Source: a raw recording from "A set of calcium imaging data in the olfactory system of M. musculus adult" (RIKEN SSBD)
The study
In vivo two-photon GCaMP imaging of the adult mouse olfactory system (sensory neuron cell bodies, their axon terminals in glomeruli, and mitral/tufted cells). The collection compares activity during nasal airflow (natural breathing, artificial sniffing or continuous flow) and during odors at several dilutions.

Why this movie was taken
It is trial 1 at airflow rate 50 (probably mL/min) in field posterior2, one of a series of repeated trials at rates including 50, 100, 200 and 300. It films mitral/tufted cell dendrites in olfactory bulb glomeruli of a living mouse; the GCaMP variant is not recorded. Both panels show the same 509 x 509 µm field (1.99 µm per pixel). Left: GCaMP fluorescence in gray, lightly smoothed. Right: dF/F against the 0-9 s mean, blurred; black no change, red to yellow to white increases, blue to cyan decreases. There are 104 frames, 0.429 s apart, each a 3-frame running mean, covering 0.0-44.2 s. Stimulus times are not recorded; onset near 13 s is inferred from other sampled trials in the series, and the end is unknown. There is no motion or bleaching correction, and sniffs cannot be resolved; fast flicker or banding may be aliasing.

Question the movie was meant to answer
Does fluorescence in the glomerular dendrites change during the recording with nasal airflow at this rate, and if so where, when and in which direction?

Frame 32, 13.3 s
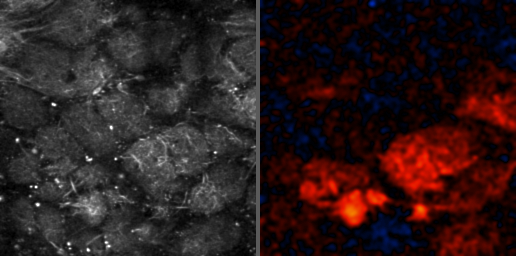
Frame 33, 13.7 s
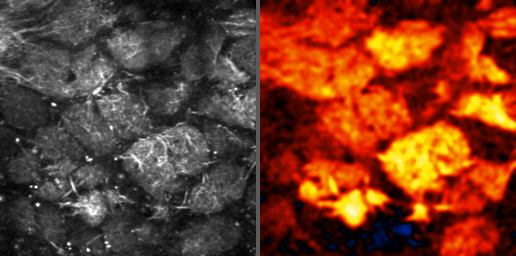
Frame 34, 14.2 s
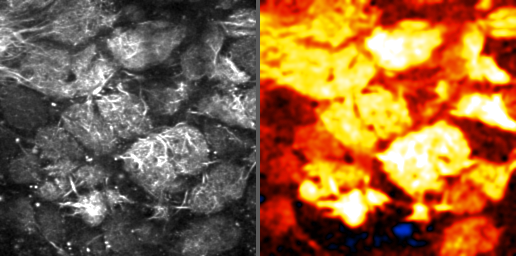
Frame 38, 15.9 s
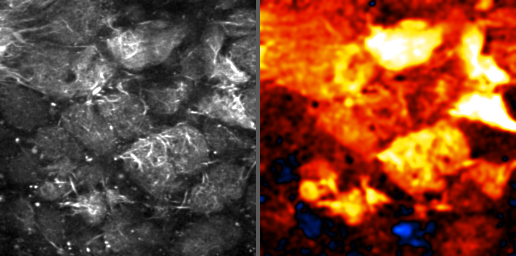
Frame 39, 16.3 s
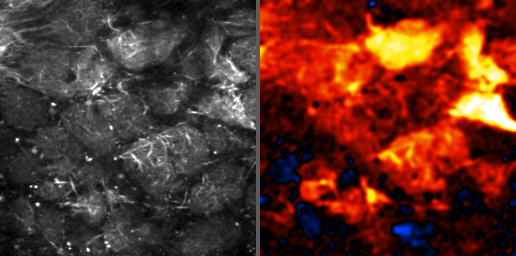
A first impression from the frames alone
Late activity occupies nearly the complement of the airflow-onset map. The frames show two largely non-overlapping maps. At 14-15 s most glomeruli are near the display ceiling, while the left-edge glomerulus, the lower-left corner, the lower-centre strip, the upper-right territory and the wedge between the right-edge tuft and the adjoining pair stay dim or fall. From about 25 to 32 s the rises sit mainly in those spared territories, and most strong onset responders are near or below baseline. The wedge is the clearest case: it is one of the darkest patches at 15.0 s and is clearly raised at 25.3-27.5 s. The notes treat the corner glomerulus as the odd one out, whereas the frames suggest an on-type and an off/late-type population. Inference: lateral inhibition followed by release, rebound excitation, or separate sensory classes preferring onset and offset of air.

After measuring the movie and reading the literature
Weak airflow responders light up when airflow stops
In one patch of a mouse's olfactory bulb, spots that reacted weakly when air began to flow through the nose were more likely than strong reactors to light up about eleven seconds later (8 or 9 of 12 against 3 or fewer of 12 in most recordings), probably because the flow had stopped, although the recordings carry no stimulus marker to prove it.

What could not be tested comes first: the files have no stimulus or breathing trace, no varied airflow duration, and no sensory-terminal recording of this field. Offset and circuit cause are therefore inferences. All data are six trials of one field, apparently one animal.

Seen: air drives most mitral/tufted tufts strongly for about two seconds, and roughly eleven seconds after onset a different, reproducible set brightens. With one ROI per territory, late rises above 8% occurred in 9 of 12 weak onset responders against 3 of 12 strong ones in the main movie. In the other five the counts were 8/11 vs 2/13, 8/12 vs 3/12, 9/12 vs 1/12, 7/12 vs 1/12 and 8/13 vs 0/11. Five of six are significant and one (50_3) is not. Early and late amplitudes are anticorrelated in all six (-0.58 to -0.80), including after neuropil subtraction and against spatially shifted maps. The late map repeats (r 0.83-0.97).

Evidence against the stronger wording "complement": three to five weak territories per movie never rise, and one middling responder, g27, does in five of six. Within strong responders there is no inverse grading, and in 200_1 the trend reverses. Without the weakest quarter of automatic segments, significance remains in only two of six. It is a bias between two groups, not a mirror image.

Timing is the firmer part. The late group's largest step falls at 24.0-24.9 s in six of six movies, and 56 of 63 individual half-rises lie at 23.6-26.2 s. At rates 100 and 200, strong glomeruli lose their plateau at 24.0-24.5 s. The simplest reading is the end of a ten-second airflow epoch. Against it, the corner glomerulus starts at about 18 s in all four rate-50 trials.

The cause is open. The corner's activity during flow is 0.46-0.62 at rate 50, 0.10 at 100 and -0.13 at 200, as release from suppression would predict, but this is one glomerulus and one trial at each higher rate. Dips during flow do not predict late rises at rate 50 and do so weakly above it. Sensory drive by falling flow or returning odor is equally viable; PMC8059884 found M/T suppression mirrored in glutamate input.

Processing: smoothing and the three-frame mean blur timing by about half a second and cannot create an eleven-second delay. Saturation (about 2% of pixels at peak) would only understate strong responders. Drift gives at most 3%. The dF/F display was not used for measurement.

Nearest opened paper: PMC3578271, odor OFF responses in juxtaglomerular neurons. Plain airflow, M/T tufts and the weak-onset bias remain. The likely source paper and Wu 2017 were unreadable, so novelty is provisional.

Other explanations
1. Sensory-side OFF drive: sensory classes preferring falling flow or return of ambient odor. For: stable and glomerulus-specific, no dip needed; PMC8059884 found M/T suppression nearly always mirrored in glutamate input. Against: nothing decisive; the test (sensory terminals in this field) could not be run. About 0.35.

2. Intrinsic post-inhibitory rebound. For: L25 and g27 dip then overshoot. Against: dip depth is a poor predictor; many late risers have no dip; late rises last several seconds. About 0.1.

3. Late excitation timed from onset, or an early component not tied to offset. For: the corner crosses 0.2 at 18.0-18.4 s in 4 of 4 rate-50 trials, well before 24 s; upper-right half-rises at 27 s. Against: the abrupt step at 24.0-24.9 s in 6 of 6 movies coincides with plateau collapse in the 2 movies that show one. Not excluded, since duration seems never varied. About 0.07 as a full account.

4. Artefact. Drift at most about 0.4 px, with no step at 24 s; simulated shift gives at most 0.03. Gray-panel saturation about 2% at the peak. Neuropil and spatial clustering tested. Undershoot in strong glomeruli can contribute to the correlation, but not to the counts of positive rises. About 0.03.

5. Breathing, arousal or vascular change at flow end: untested; would have to be glomerulus-specific. About 0.05.

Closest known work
Nearest opened: PMC3578271 (keyword passages). Juxtaglomerular neurons show calcium OFF responses to odor, proved by varying pulse length. Same: offset-locked calcium rise in the bulb in vivo. Differs: odor rather than plain airflow; interneurons rather than mitral/tufted tufts; offset proved there, only inferred here. Left as new: plain airflow, M/T tufts, and the weak-onset bias of the late group in one field.

PMC6397952 (opened): M/T cells selective for concentration increments or decrements, likened to ON/OFF; odor, single units.

PMC8059884 (opened): M/T suppression mirrored in glutamate input; bears on mechanism.

PMC13116878 (opened), PMC12506969 (opened), PMC3027679 (opened): airflow-related bulb activity; no offset map in passages read.

PMC6596515 (Wu 2017, airflow patterns in the bulb): tried, not available. PMC6367436 and PMC11908152 (lateral/interglomerular inhibition): search openings only.

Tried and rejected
- Drift/focus, neuropil glow, corner as sole driver, field-scale clustering alone: each failed to explain the result.
- Suppression depth as general predictor: came out against at rate 50.
- A graded inverse relation across all responders: not supported within strong responders and weak without the lowest quarter.
- First automatic segmentation failed and was rerun; it is coarse and used late frames of three of the movies, so it is only supporting.
- Could not run: varied airflow duration, stimulus or respiration traces, sensory terminals, other fields/animals, rate 300 and 200_3 (five-movie limit).

